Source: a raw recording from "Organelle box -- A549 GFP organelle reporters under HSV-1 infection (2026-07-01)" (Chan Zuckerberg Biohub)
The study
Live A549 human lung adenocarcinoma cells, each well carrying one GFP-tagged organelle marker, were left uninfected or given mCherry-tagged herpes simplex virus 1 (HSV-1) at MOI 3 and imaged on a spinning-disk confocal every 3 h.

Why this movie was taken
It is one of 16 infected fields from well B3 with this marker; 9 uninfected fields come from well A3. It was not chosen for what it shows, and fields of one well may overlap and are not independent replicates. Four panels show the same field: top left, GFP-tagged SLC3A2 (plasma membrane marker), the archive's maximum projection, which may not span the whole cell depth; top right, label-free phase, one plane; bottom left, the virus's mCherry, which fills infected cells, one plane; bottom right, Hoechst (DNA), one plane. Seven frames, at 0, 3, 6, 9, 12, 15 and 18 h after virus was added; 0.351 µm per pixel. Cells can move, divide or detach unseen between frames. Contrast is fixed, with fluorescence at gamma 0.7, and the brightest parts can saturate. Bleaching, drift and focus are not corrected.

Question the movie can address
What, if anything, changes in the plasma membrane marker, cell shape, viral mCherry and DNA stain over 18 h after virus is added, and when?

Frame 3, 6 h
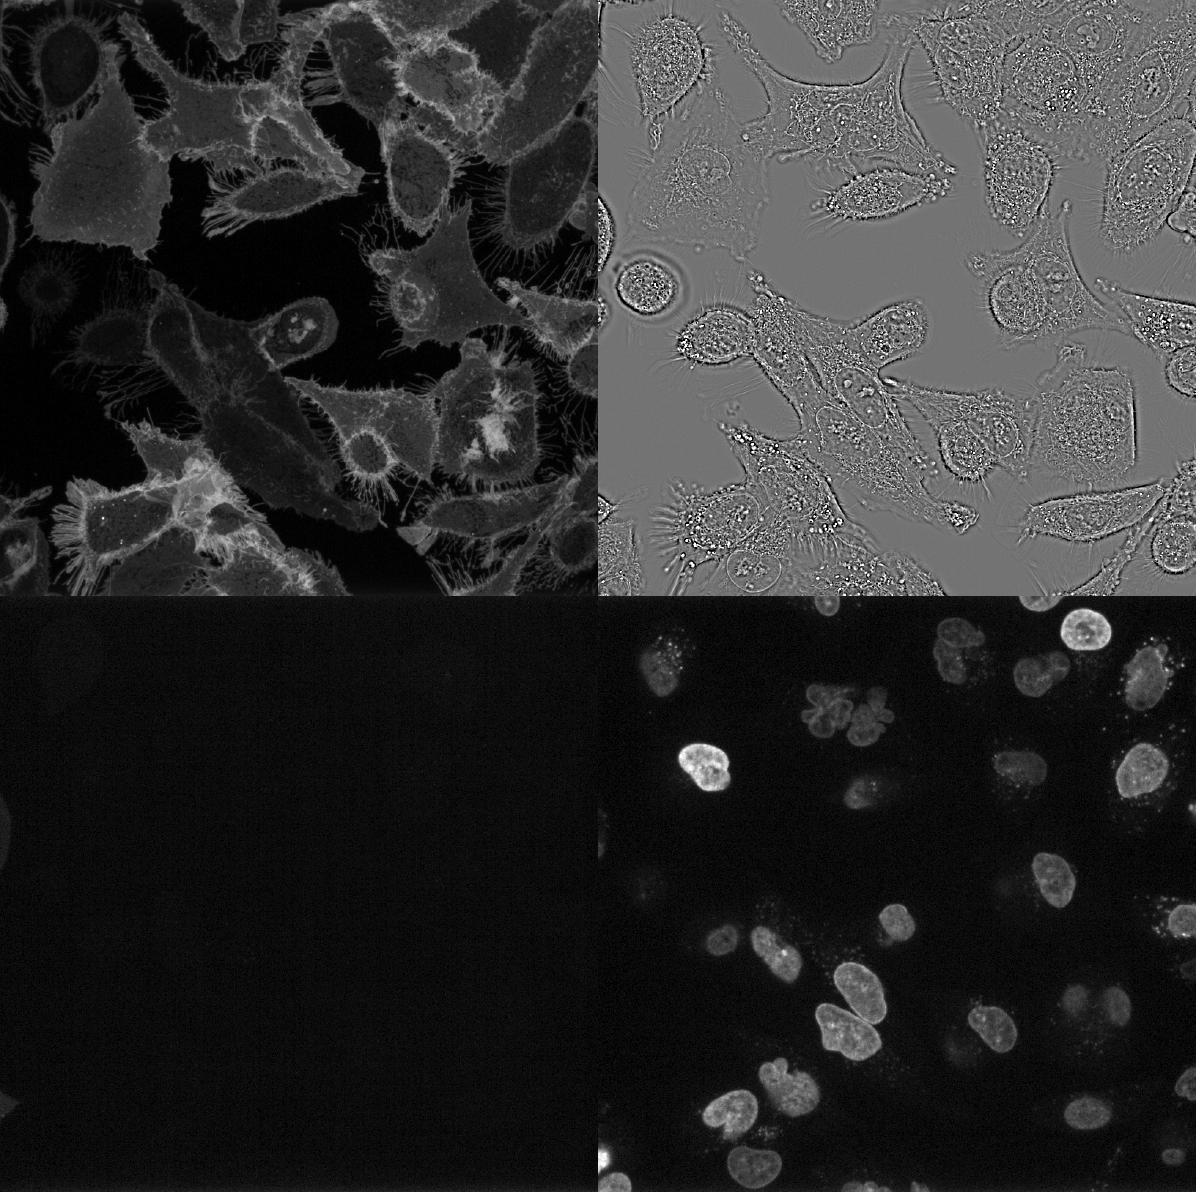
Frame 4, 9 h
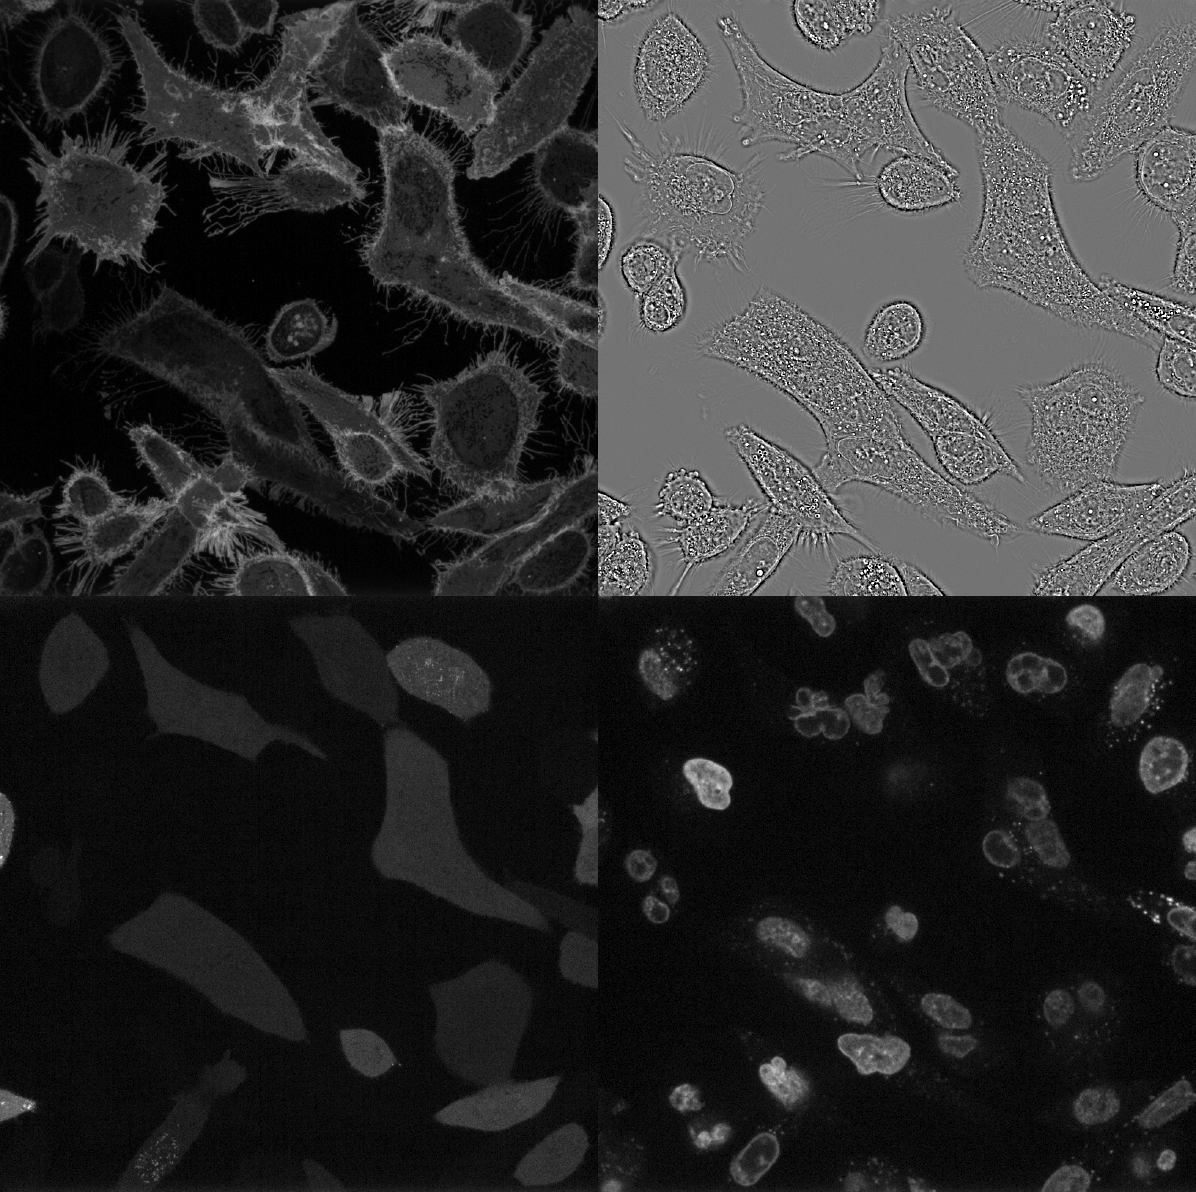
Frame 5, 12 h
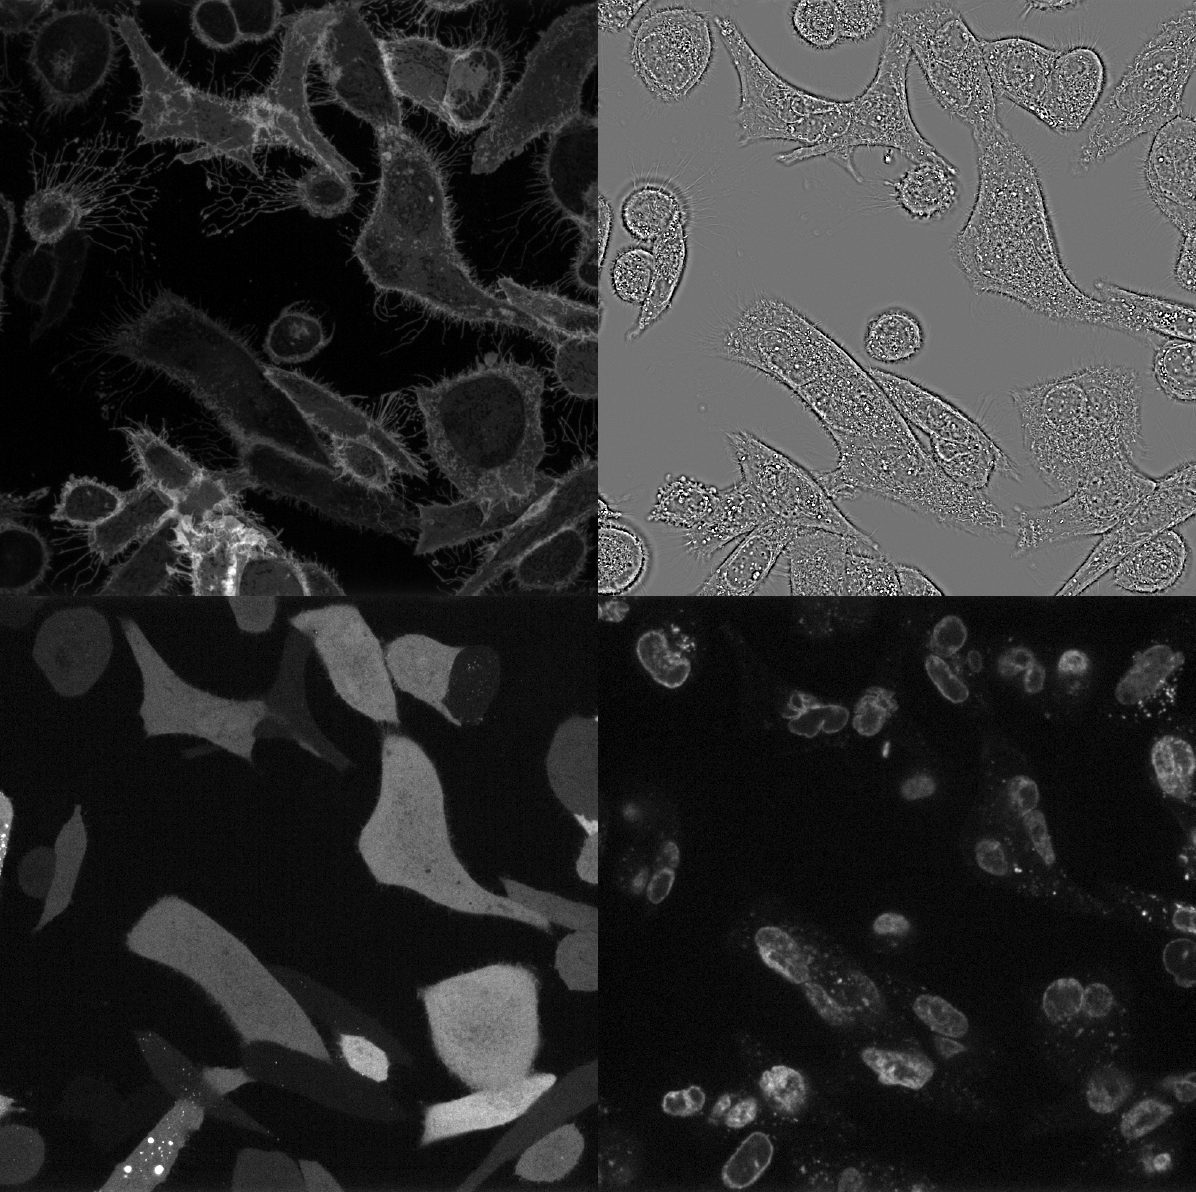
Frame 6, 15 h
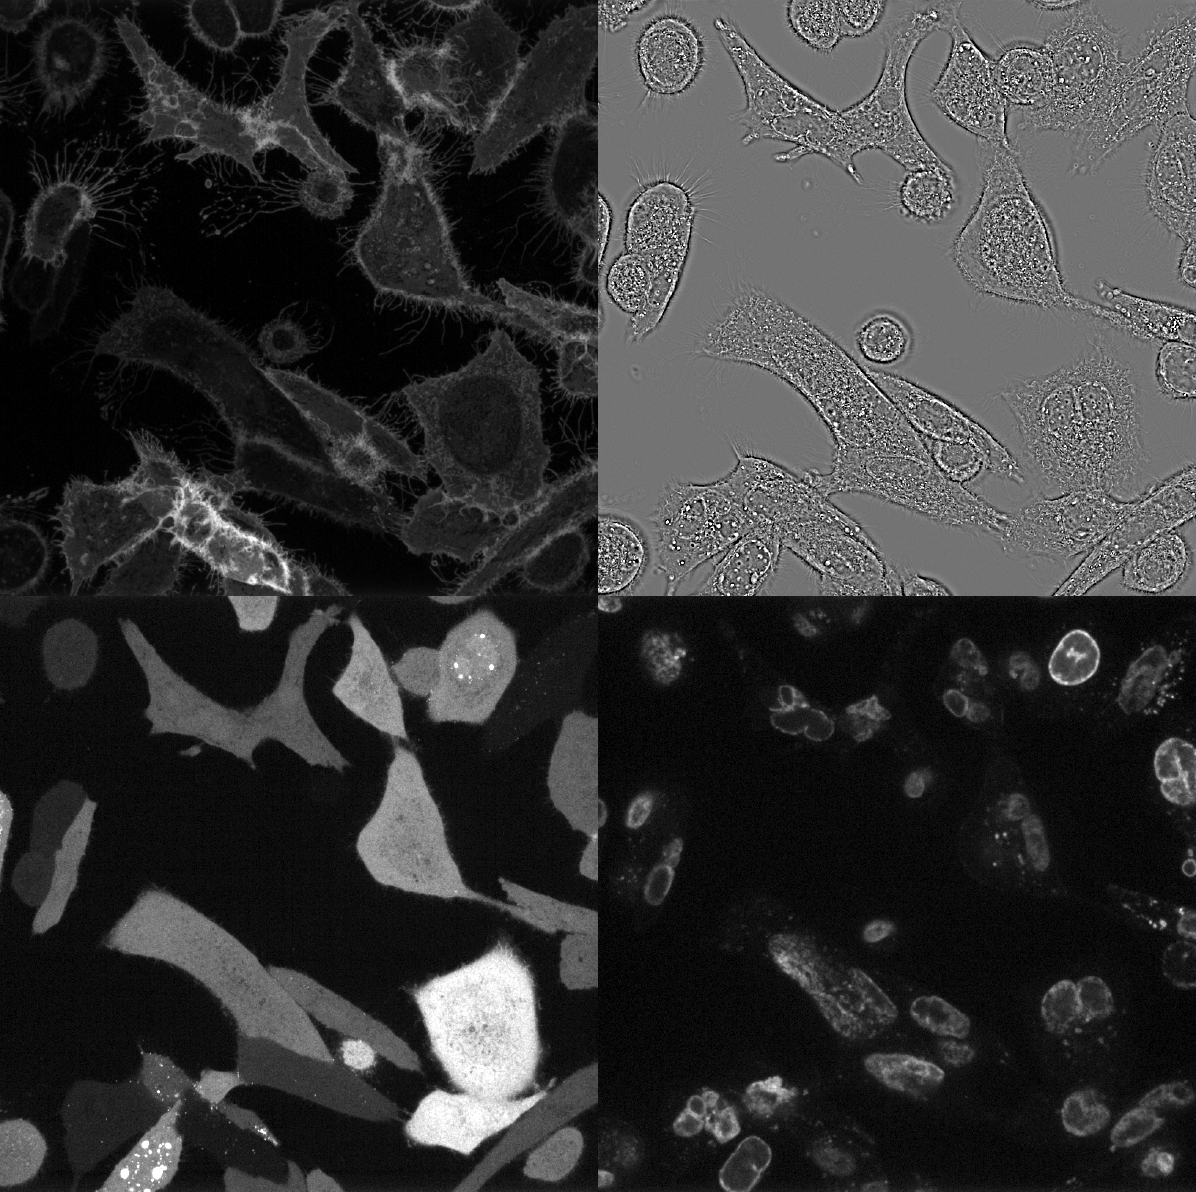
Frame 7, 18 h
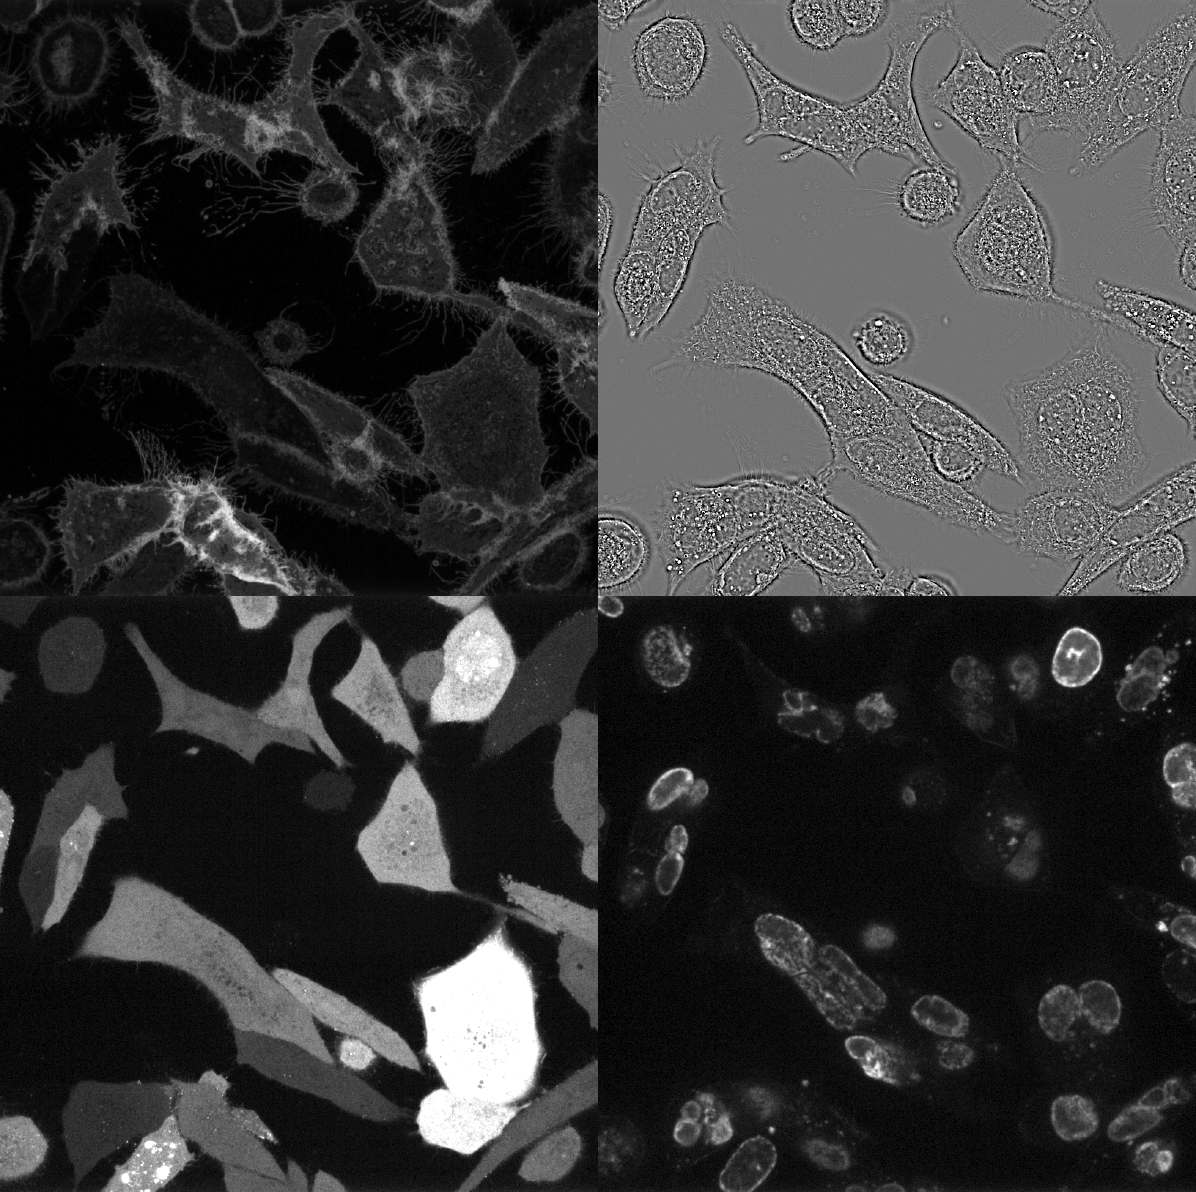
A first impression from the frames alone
Cells retract before most show viral reporter, and one re-spreads as its reporter rises. Seen: at 6 h most cells pull in and leave SLC3A2-positive fringes while mCherry is near background. The star cell retracts by 9 h and balls up at 12 h with no visible mCherry. It becomes oval at 15 h with dim mCherry and has re-spread by 18 h with a crisp Hoechst rim. The uninfected fields described in the notes spread instead. Inference: retraction could be a transient response to entry, to virion components or to early viral genes, separable from late expression and partly reversible. Reporter delay and the single mCherry plane could explain part of the order.

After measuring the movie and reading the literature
Some infected cells shrink before virus reporter shows
In one herpes-infected well, 42 of 49 cell nuclei whose surroundings looked pulled-in at 6 h had no detectable red virus reporter, although other cells turned red without visibly shrinking; one followed cell balled up before turning red and then appeared to flatten part of the way back.

What is missing comes first. No mock inoculum, inactivated virus or immediate-early stain is available, one well represents each condition, and only one cell was followed from frame to frame with measurements. Cause is therefore untested.

Seen: infected cells pull in and leave SLC3A2-positive fibres. Covered area in the main movie falls from 0.85 at 3 h to 0.75 at 6 h and 0.59 at 18 h, with single-plane phase falling too, while two uninfected fields fill to about 0.99. Field-wide retraction appears in three distinct infected areas (four movies, two overlapping) and in neither uninfected movie. A phase proxy is already raised at 3 h in three infected movies, so onset may be earlier than 6 h.

Detectable mCherry rises from 6% of nuclei at 6 h to 74% at 9 h in the main movie. At 6 h, 42 of 49 nuclei scored as retracted in the three areas were below the reporter threshold. Two counts limit this. Only 8 of 25 main-movie nuclei were scored as retracted at 6 h, so 'most cells' is not supported by the proxy. At 9 h flat but red nuclei (22) outnumber retracted ones without red (13). Retraction precedes the reporter in some cells, not as a rule, and in B_3_14 the two are correlated.

The star cell shrinks from about 2,200 to about 400 µm² between 6 and 12 h while mCherry stays at 3.5 units or less; a touching cell reads 38 in the same plane. It is red at 15 h and extends by 18 h. Its 18 h area, 590 µm², comes from mCherry rather than GFP, and GFP areas disagree with threshold, so partial re-spreading rests mainly on the images. A lower-left pair may do the same, with uncertain identity.

Could processing produce it? The GFP maximum projection hides height, but phase is one plane and agrees. The single mCherry plane could miss rounded cells. The proxy averages a 45 px neighbourhood and so mixes neighbours, and dropping edge nuclei leaves out two red objects cut by the left edge of the main movie at 6 h. Stray light reached 7 units in empty areas at 18 h, so late positive fractions are upper limits. Three-hour frames can hide divisions.

The simplest reading (inference) is early cytopathic retraction in an unsynchronised infection with a lagging reporter. The nearest known result opened is vaccinia contraction followed by respreading; early herpesvirus rounding is known for cytomegalovirus. What is left is one HSV-1 cell, perhaps two or three, that seem to recover partly: a lead, not a result.

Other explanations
These overlap and do not sum to 1.
1. Reporter lag: retraction follows viral gene expression that mCherry shows late; about 0.6. Not excluded; promoter and maturation time are not stated and immediate-early proteins are not imaged. Compatible with the best explanation.
2. Virion component or entry signalling without new gene expression: about 0.15. For: the proxy is already 0.11-0.33 at 3 h in four infected fields. Against: the star cell stays flat to 6 h, but its entry time is unknown.
3. Inoculum, medium or well effect: about 0.15. For: one well per condition, no mock inoculum, some change by 3 h. Against: cell-to-cell asynchrony and mCherry in most cells later.
4. Paracrine signal from cells infected earlier: about 0.1; untested.
5. Star cell missed by the mCherry plane at 12 h: about 0.1. For: its Hoechst is faint, so the nucleus is partly out of plane. Against: a touching round cell reads 38 in that plane. Its own 3.5 units may be stray light.
6. Fusion with the bright neighbour: about 0.05. Against: the three cells keep distinct mCherry (120, 68, 338) at 18 h with sharp borders.
7. Mitotic rounding of the star cell: about 0.05. Against: no condensed chromosomes or clear daughters; 3 h gaps could miss them.
8. Identity swap: about 0.05 for the star cell (12 h fibres cover its 9 h footprint, GFP brighter than its neighbours); higher for the lower-left pair, where division or fusion is not excluded.
9. GFP fading or drift as the cause of the area fall: under 0.05; phase falls too.
10. Star cell's apparent re-spread is a change of overlap with its neighbours or of measurement channel: about 0.25. Against: new pointed edges at 18 h in GFP, phase and mCherry.

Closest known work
Nearest, opened in passages: PMC5425256. Vaccinia F11 is required for contraction in HeLa and U-2 OS cells, maximal at about 3 h 40 min in HeLa cells, after which infected cells begin to respread. Same: virus-driven contraction then respreading. Differs: poxvirus, cause tested, cell area quantified. Left as possibly new here: the same sequence in one HSV-1-infected A549 cell, cause untested.
PMC5686157, opened in passages: MCMV M25 and rounding; its introduction says HCMV rounding can occur by 6 h, before viral DNA replication, requires early viral protein synthesis and is not caused by UV-inactivated virus. Same: herpesvirus rounding before late events. Differs: betaherpesvirus; no respreading in the passages read.
PMC5671993, opened in passages: onset of mCherry from HSV-1 varies by more than 3 h between cells. Differs: no shape measurement in the passages read.
PMC5850386, opened in passages: review; US3 and actin stress fibre breakdown. Differs: no timing against a reporter in the passages read.
PMC10385634, opened in passages: ICP4-linked Rap1b and membrane remodelling in corneal cells. Differs: stress fibres, lamellipodia and filopodia, not retraction.
PMC9262197, opened in passages: HSV-1 organelle remodelling; no retraction result in the passages read.
PMC8112686, opened: no match for herpes; not relevant.

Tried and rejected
GFP area alone was not trusted because GFP dims in infected fields; phase was added. Star-cell GFP segmentation failed at 0, 3, 6 and 12-18 h; with isolating boxes it worked at 0-12 h but depended on threshold at 15-18 h (573, 143, 78 µm² at 15 h; 884, 492, 135 at 18 h, for thresholds 22, 30, 38), where the lowest may include neighbours. The 18 h area was therefore taken from mCherry level, a different channel from the 12 h area; the 15 h mCherry band gave 174 µm² and was judged a failure.
Correlations of retraction proxy with mCherry: 6 h rho 0.18 (main, p 0.38), 0.24 (B_3_1, p 0.14), 0.61 (B_3_14, p 0.001); 9 h 0.22 (p 0.27), 0.01 (p 0.96), 0.56 (p 0.008). Recovery after 12 h is mixed: high phase texture falls slightly in three infected fields, but the retracted fraction per nucleus in B_3_14 rises from 0.64 to 0.75 and GFP cover never recovers.
Not run: per-cell tracking of all cells, blind count of re-spreading cells, same-channel area of the star cell from phase.

